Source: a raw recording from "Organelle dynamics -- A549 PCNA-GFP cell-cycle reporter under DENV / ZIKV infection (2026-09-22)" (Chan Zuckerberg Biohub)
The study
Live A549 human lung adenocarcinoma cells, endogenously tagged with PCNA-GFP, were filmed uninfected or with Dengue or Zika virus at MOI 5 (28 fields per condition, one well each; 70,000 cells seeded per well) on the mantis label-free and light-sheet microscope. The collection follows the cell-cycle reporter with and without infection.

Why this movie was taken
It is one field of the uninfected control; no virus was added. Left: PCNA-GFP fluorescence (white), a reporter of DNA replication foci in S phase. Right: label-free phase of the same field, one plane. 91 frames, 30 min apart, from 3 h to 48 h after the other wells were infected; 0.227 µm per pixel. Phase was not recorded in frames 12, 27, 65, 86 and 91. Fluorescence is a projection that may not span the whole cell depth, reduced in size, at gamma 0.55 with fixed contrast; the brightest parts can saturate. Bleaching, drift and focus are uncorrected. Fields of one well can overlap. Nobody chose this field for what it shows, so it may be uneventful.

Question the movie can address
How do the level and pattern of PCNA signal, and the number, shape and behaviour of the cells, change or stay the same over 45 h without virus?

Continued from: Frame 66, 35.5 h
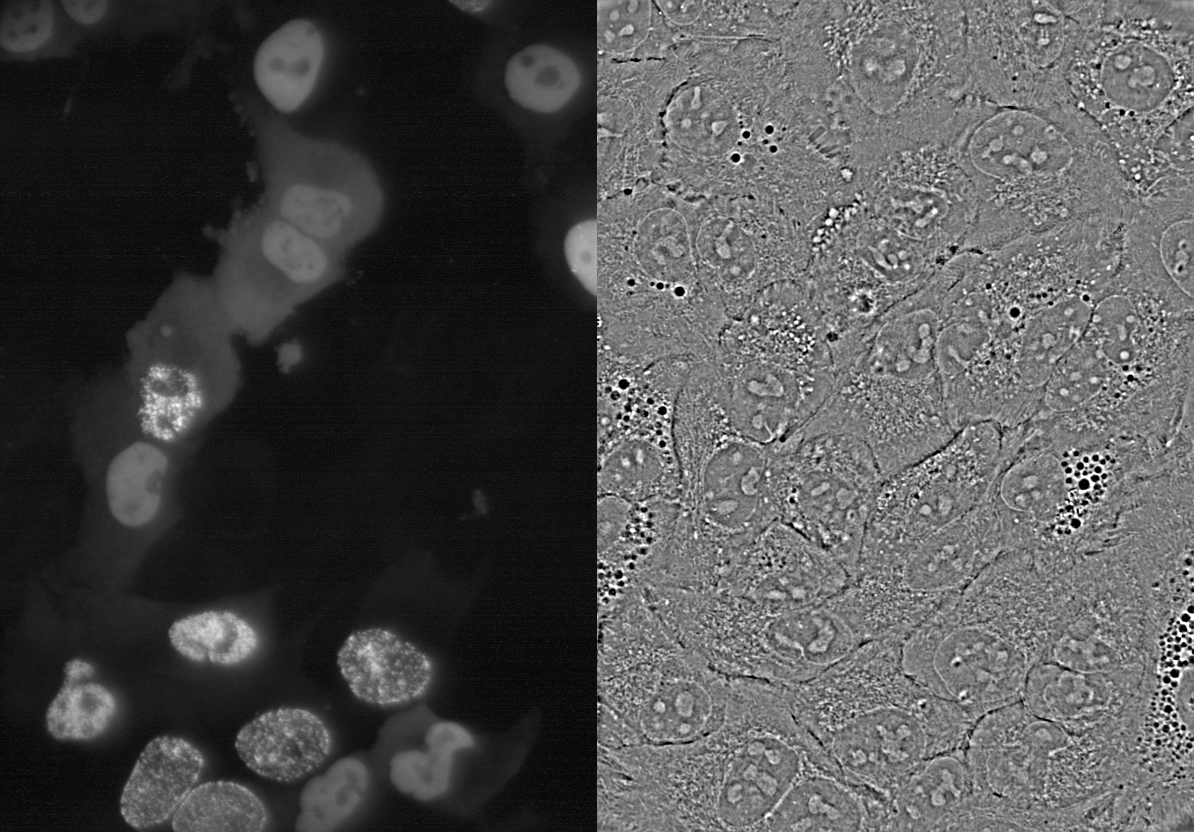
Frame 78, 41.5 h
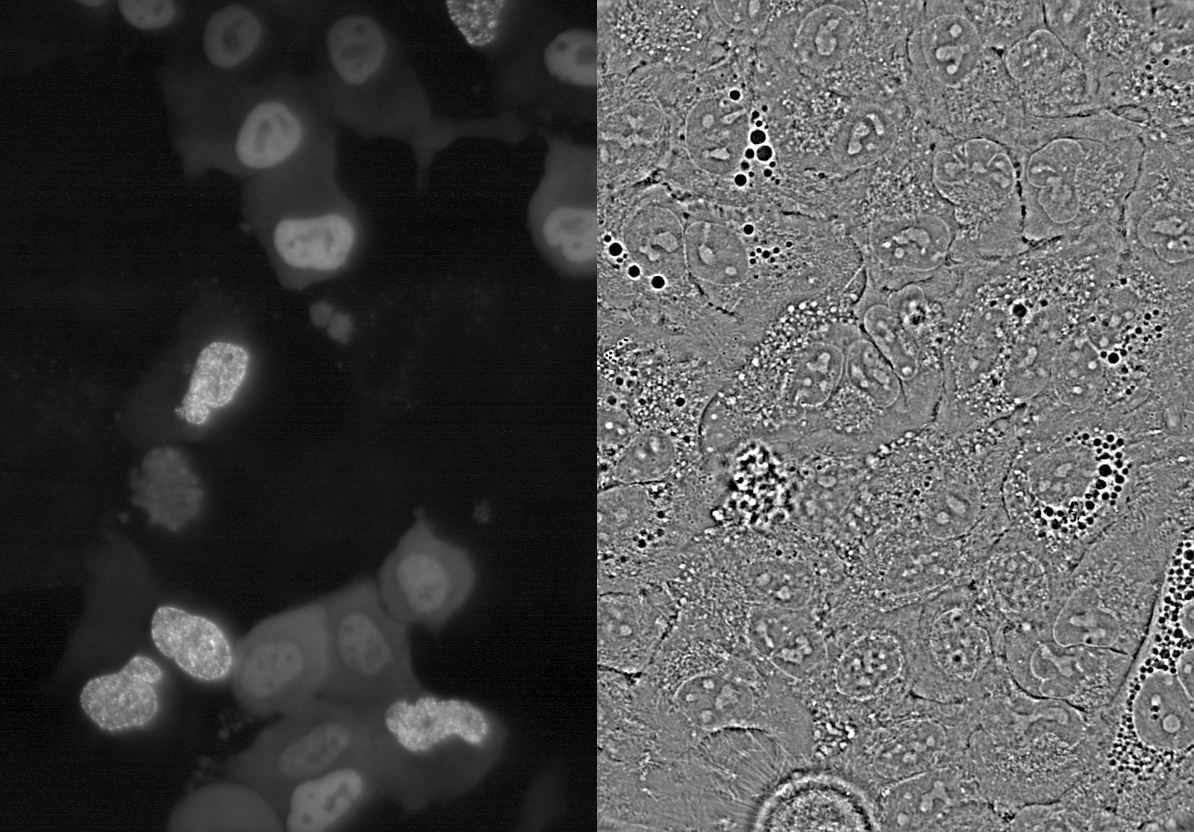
The left-hand daughter that stayed in G1 dies, probably by apoptosis. Its nucleus is intact and smooth at 38.0 h; by 38.5 h its PCNA has spilled into a collapsing, granule-packed cell, which then shrinks to a knobbly remnant. Earlier blebbing dividers reflattened within about an hour, but this cell stays fragmented for 3 h, yields no daughters and never showed replication foci. Cell death thus occurs without virus, for reasons unknown. Its sister keeps replicating, its coarse, clumped foci giving way to a dense, finer pattern.

Elsewhere divisions come as a wave. The top G2 cell is a mitotic disc at 37.0 h and has two daughter nuclei by 38.0 h; the right-hand cell rounds and blebs at the field edge by 39.0 h. The lower cells finish S phase: two replace large late-S foci with smooth PCNA by 37.5 h, and at 40.5 h one is a mitotic disc with a dark chromosome plate and the other has split. Their four daughters are now re-importing PCNA, while another cell rounds at the bottom edge. The lower-right lobed nucleus enters S at 37.0 h, about 12.5 h after birth, while its sister stays smooth. The central daughters, now well separated and in G1, make failed cytokinesis unlikely.

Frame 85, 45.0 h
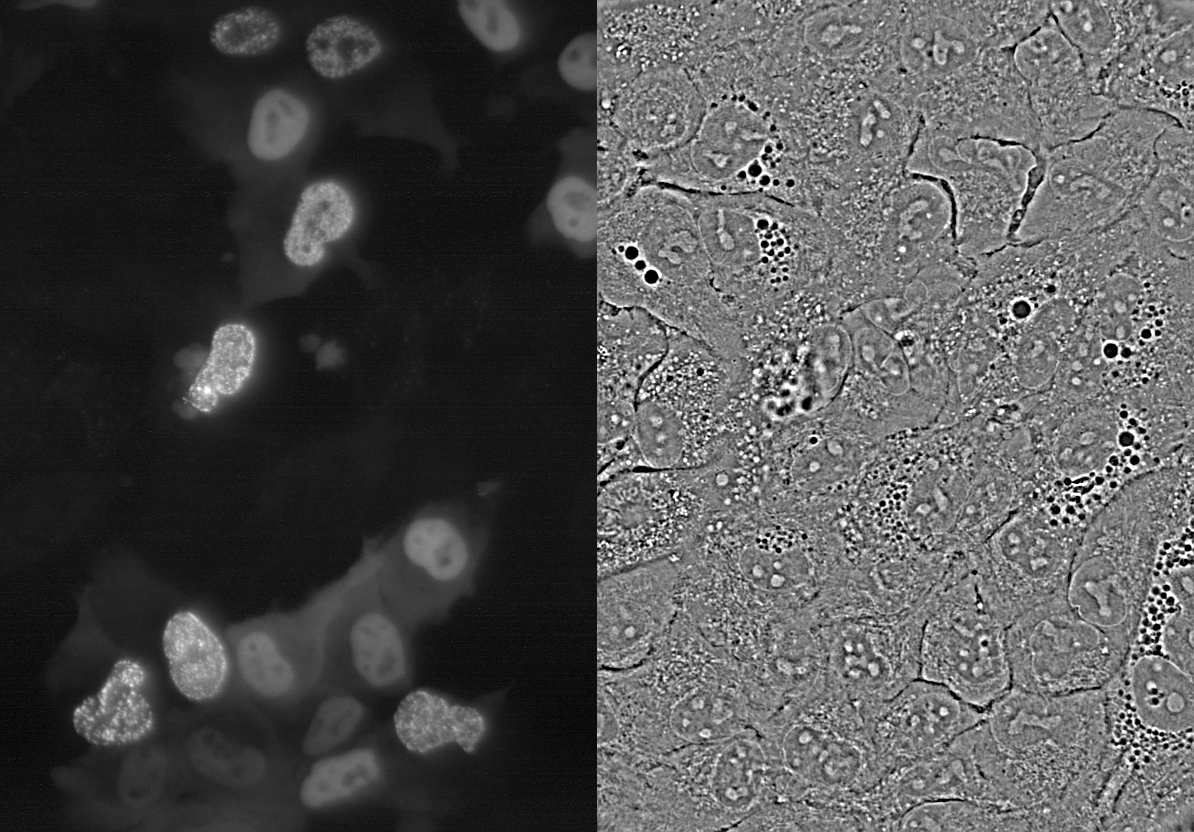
The dead left-hand daughter is being cleared or dispersed as its surviving sister keeps replicating. Its rounded remnant reaches the sister's nucleus by 43.0 h, then breaks into a few dim PCNA-containing blobs, while the refractile mass stays pressed against that nucleus. The sister or a neighbour is probably engulfing the debris, although in projection it could simply lie on top.

New S-phase entries show that crowding has not stopped the cycle. One central daughter gains foci at 42.0 h, about 7.5 h after birth, while its apparent sister remains smooth. Both top nuclei, probably daughters of the cell that divided by 38.0 h, follow: the right one by 43.0 h, the left by 44.5 h. The top-edge nucleus loses its late foci by 44.0 h, entering G2.

The lower-left lobed nucleus gathers brighter, coarser foci after about 11 h of S phase, approaching its end. The bottom mitotic cell has divided by 42.0 h; its daughters re-form dim nuclei. Nearly PCNA-negative cells also round or bleb at 43.0 and 44.0 h, then reflatten, probably dividing.

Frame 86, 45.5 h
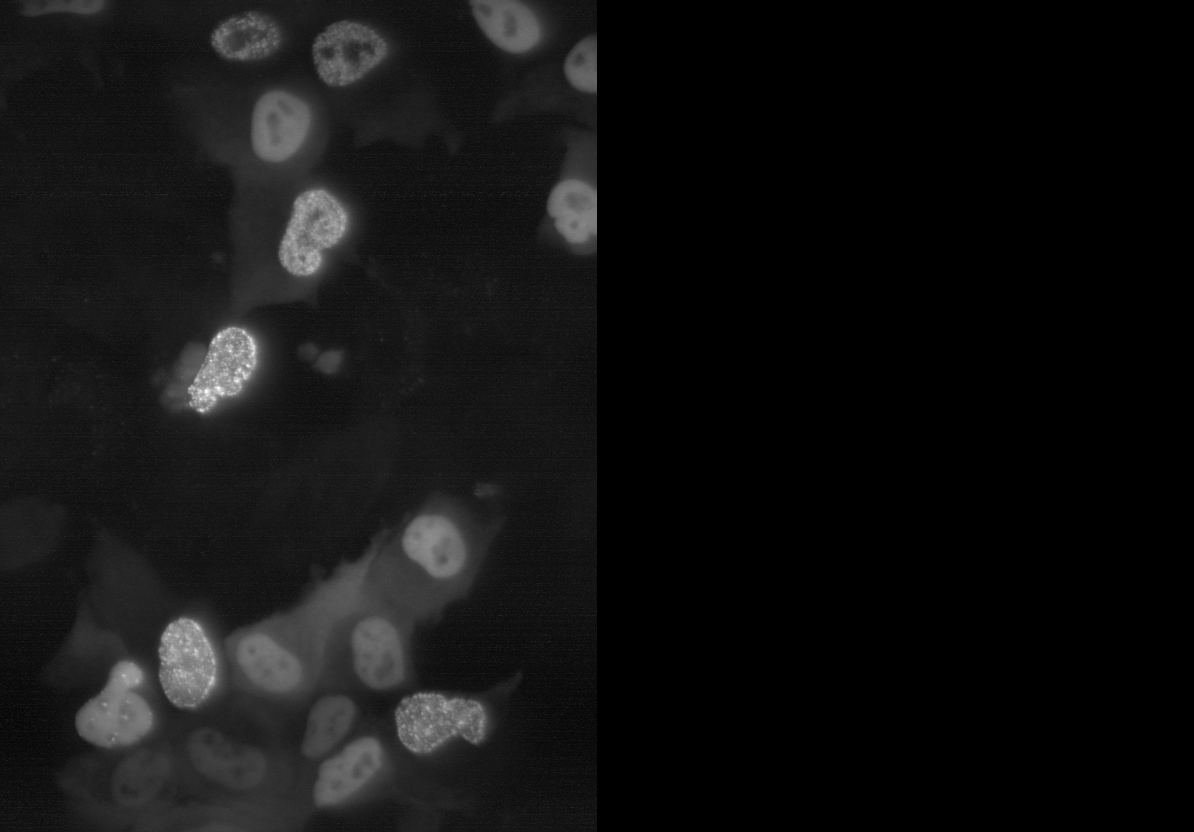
The lower-left lobed nucleus is finishing replication. The bright, coarse PCNA foci it held at 45.0 h are reduced to a few small specks over smooth signal in both lobes, so most clamps came off its DNA within this half hour. Having started at 34.0 h, its S phase has lasted about 11.5 h, shorter than the roughly 14 h of the central cell earlier. The oval nucleus beside it, its sister, began at the same time and is still full of foci.

The surviving left-hand sister, about 10 h into S, now has brighter, more discrete foci, many along its rim, consistent with progress toward late S. Its small lower lobe carries foci too, so the DNA there is also replicating. The dead sister's PCNA-containing blobs remain against it, rearranged and more diffuse, but without phase I cannot tell whether they are being engulfed.

The replicating central daughter stays finely speckled while its apparent sister is still smooth. The top pair also remain in S, and no PCNA-bright cell has entered mitosis.

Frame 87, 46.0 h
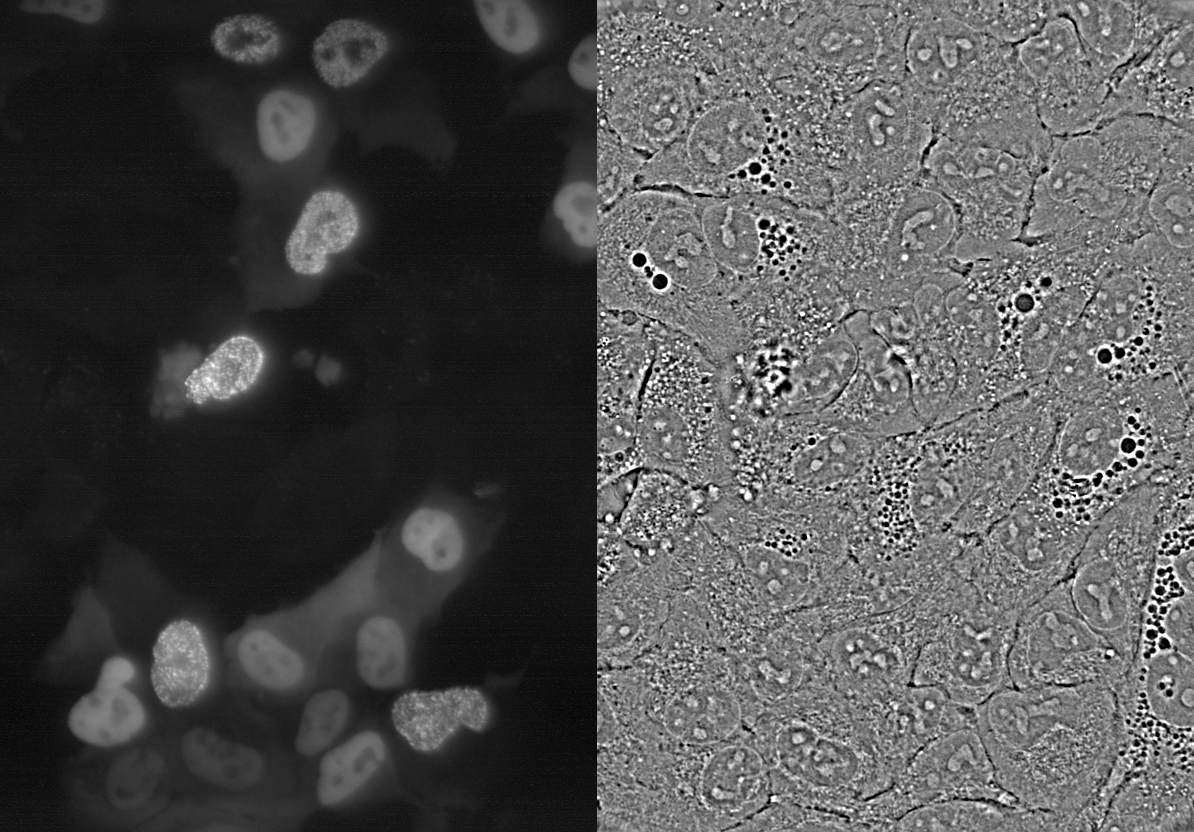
The lower-left lobed nucleus has finished S phase: its last PCNA specks are gone and both lobes are smooth, so the remaining clamps have been unloaded and the cell is now in G2. The oval nucleus beside it still replicates, with many foci inside and along its rim. The four lower daughters stay smooth, still in G1 about 5.5 h after division.

The surviving left-hand sister keeps dense foci, including in its small lobe, while its nucleus shifts and becomes more oval. Phase, recorded again, shows that its dead sister's PCNA-containing debris coincides with a refractile mass pressed against this nucleus. The debris has therefore not been cleared, and one plane cannot show whether it has been engulfed.

At the left edge, a very faint fluorescent disc is no longer distinct and a compact, granular cell lies nearby between open crevices. It may be a nearly PCNA-negative cell that has just divided, its faint glow perhaps only background from a thicker cell. Elsewhere the sheet remains nearly continuous, with replication continuing within it.

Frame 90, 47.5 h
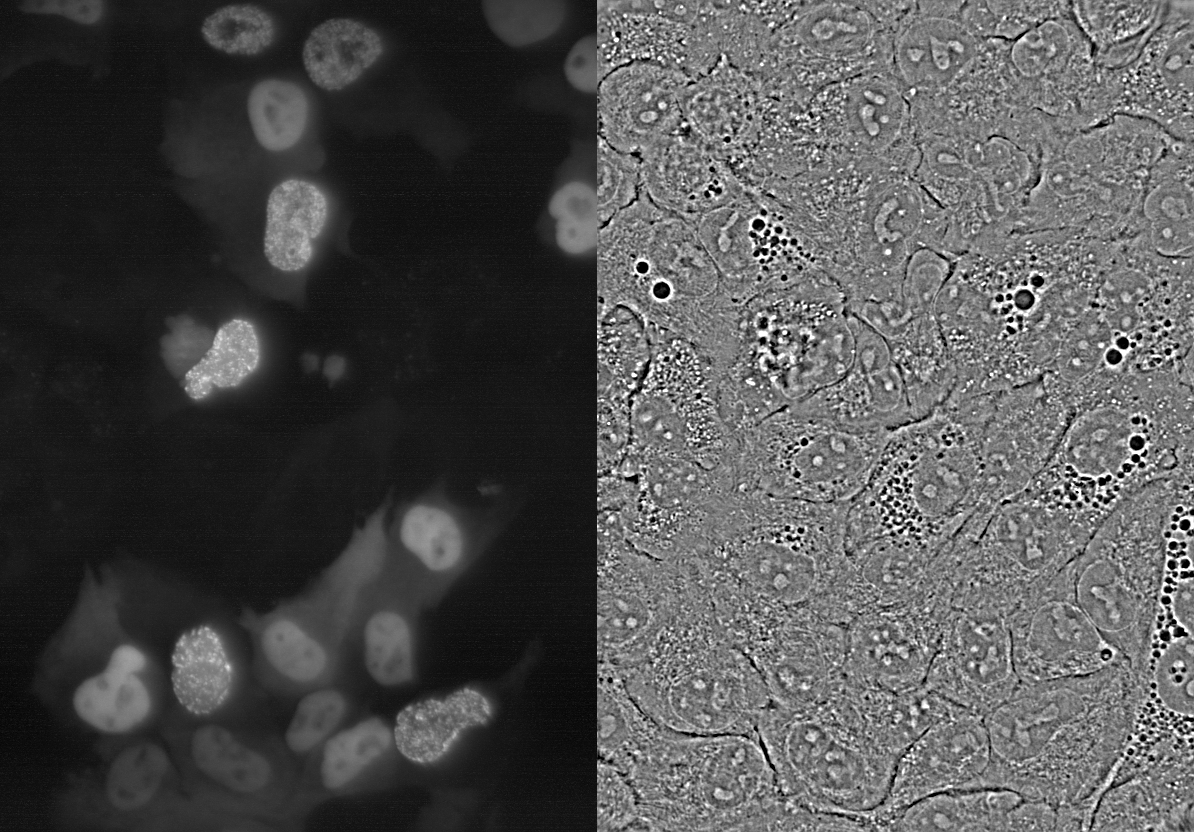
Mitosis continues in the crowded sheet. The top-edge G2 cell probably enters mitosis between 47.0 and 47.5 h: its nuclear PCNA becomes a broader, dimmer, uniform disc and its body rounds in phase, fitting envelope breakdown about 3–3.5 h after its late foci vanished. A droplet-bearing, nearly PCNA-negative cell near the upper left contracts by 46.5 h, is two blebbing bodies at 47.0 h and has reflattened by 47.5 h, so it apparently divided. The compact cell at the left edge also reflattened by 46.5 h, consistent with recent division.

The oval lower-left nucleus develops larger, brighter foci, some at its rim, approaching late S; its lobed neighbour stays in G2. One central daughter keeps replicating while its apparent sister still lacks foci about 13 h after birth.

The surviving left-hand sister is still replicating after about 12 h, lobe included. Its dead sister's debris shifts around the nucleus and its refractile granules now overlap it more, which could mean engulfment but also simple overlap.

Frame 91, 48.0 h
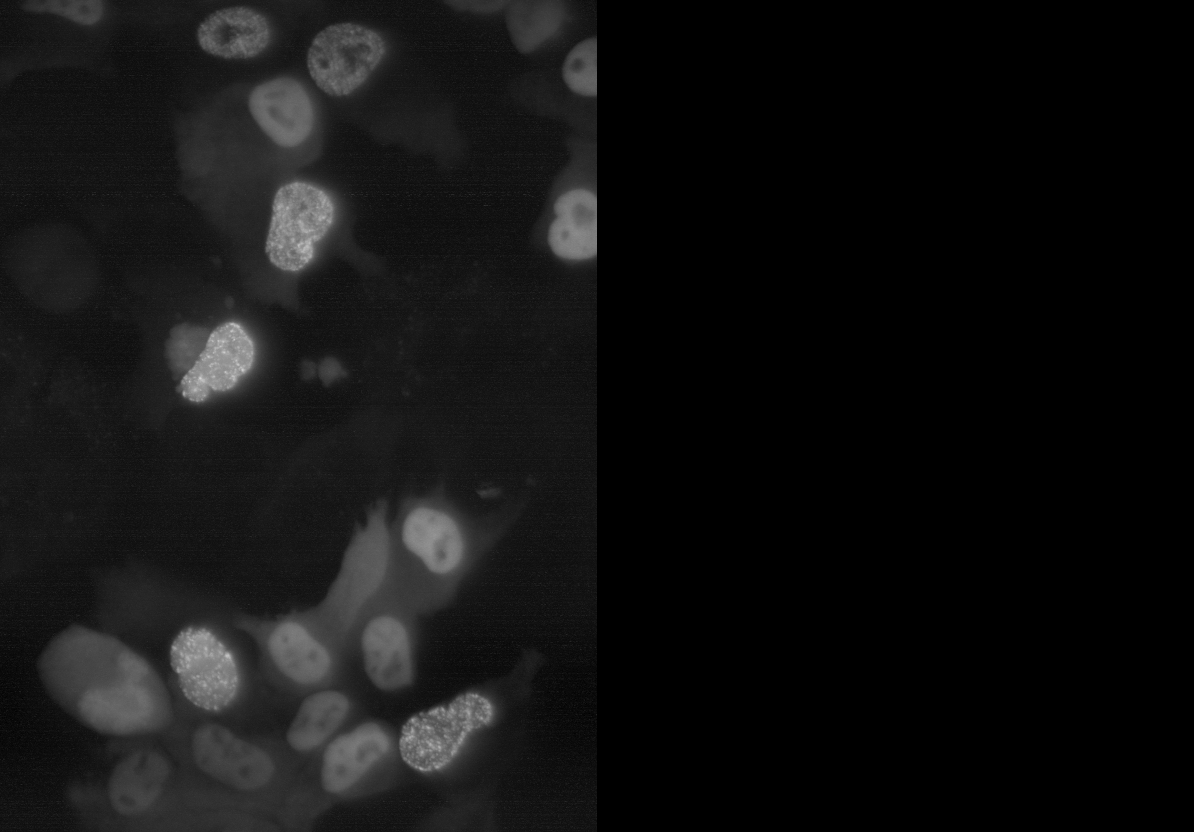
The lower-left lobed cell is entering mitosis about 2 h after its last replication foci vanished, a G2 close to those timed earlier. Its PCNA now fills a broad, smooth-edged oval body, but a brighter patch remains at one end, roughly where the nucleus was. The envelope has probably just broken down, with the clamp caught before it mixes fully with the cytoplasm; a partly overlapping structure is less likely. I see no chromosome plate.

A very faint fluorescent disc has also appeared near the left edge, probably a nearly PCNA-negative cell rounding for mitosis, although the glow may be background from a thicker cell rather than the clamp. The top-edge mitotic cell has narrowed, with a second PCNA-containing body beside it, suggesting division, though it is cut off by the field edge.

The oval nucleus still holds bright late-S foci, and the surviving left-hand sister is still replicating after about 12.5 h, with debris alongside. One central daughter replicates while its apparent sister stays smooth. So cells still cycle and divide at 48 h, although missing phase prevents judging crowding here.

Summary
PCNA clamps load onto replicating DNA and come off when copying ends, so the reporter tracks single cells through the cycle. S-phase foci, fine in several nuclei at first, become large and bright, then vanish within about an hour (central cell, 30.0–31.5 h). Smooth G2 follows, and envelope breakdown spreads PCNA through the rounding cell (8.5, 16.5, 33.5 h). Daughters re-import it into dim nuclei as they respread.

In cells followed from start to finish, S phase took about 11.5–16.5 h (central cell 14 h), longer than the 7 h reported for HeLa (PMC11311332), and G2 about 1.5–3.5 h. G1 ranged from about 5.5 h to 21 h, and one upper-right cell, newly divided at about 10.5 h, showed no foci by 48 h. Divisions recurred from 4.0 h to the end. Bare substrate fell from 13% at 3.0 h to under 1% by 20–21 h and none by 27 h, yet S-phase entry and mitosis continued. One left-hand daughter died by 38.5 h, probably by apoptosis, and its debris stayed against its replicating sister.

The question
The movie answers partly. The PCNA pattern is clear: cells pass repeatedly from smooth to focal to smooth to diffuse, and cycling cells are still in mixed stages at 48.0 h, with no common arrest. PCNA-bright nuclei roughly double (about 9 at 3.0 h, 20 at 48.0 h), though cells also cross the field edges. Cells go from spread and motile beside gaps (15.5 h) to packed in a continuous sheet (29.0, 41.5 h), rounding and blebbing briefly at division. One clear death was seen.

PCNA level is less certain. Mean nuclear signal roughly tripled from G1 to G2 in the central cell and doubled in the right-hand one, but fell slightly in the top cell. Bleaching, saturation and projection prevent a 45 h trend. Many cells carry almost no nuclear signal yet divide, so the reporter follows only a subset; their weak cytoplasmic glow may be autofluorescence.

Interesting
Sisters often diverge. Of the pair born near 26.0 h, one entered S at 35.5 h and the other died. Sisters born at 9.0 h entered S at 17.5 and 22.0 h. In pairs born near 24.5 and 34.5 h, one entered S at 37.0 or 42.0 h while the other was still smooth at 48.0 h. Yet two lower-left sisters entered together at 34.0 h. Unequal inherited damage or p21 could explain this; in RPE1 cells, high p21 arrests some daughters and only one sister carries a damage focus in 29% of divisions (PMC5364389). Test: lineage tracking with p21 and 53BP1 reporters.

Lobed nuclei still cycle. The lower-left lobed nucleus showed foci in both lobes, completed S in about 12 h and probably entered mitosis at 48.0 h. Its lobes may reflect imperfect reassembly after division or mechanical squeezing. I am confident that it replicated, but not of the cause. Test: lamin and histone imaging across densities.

Dark round droplets rise from fewer than 10 at 3.0 h to more than 100 after 40 h, mostly once the sheet has closed; two other control fields rise less. They may be lipid stored as the culture crowds. I am fairly sure of the increase and unsure of their identity, since focus alters phase contrast. Test: a neutral-lipid dye, varying density and medium. This matters for the infected wells because, in hepatoma cells, Zika shrinks lipid droplets through lipophagy (PMC9667116).

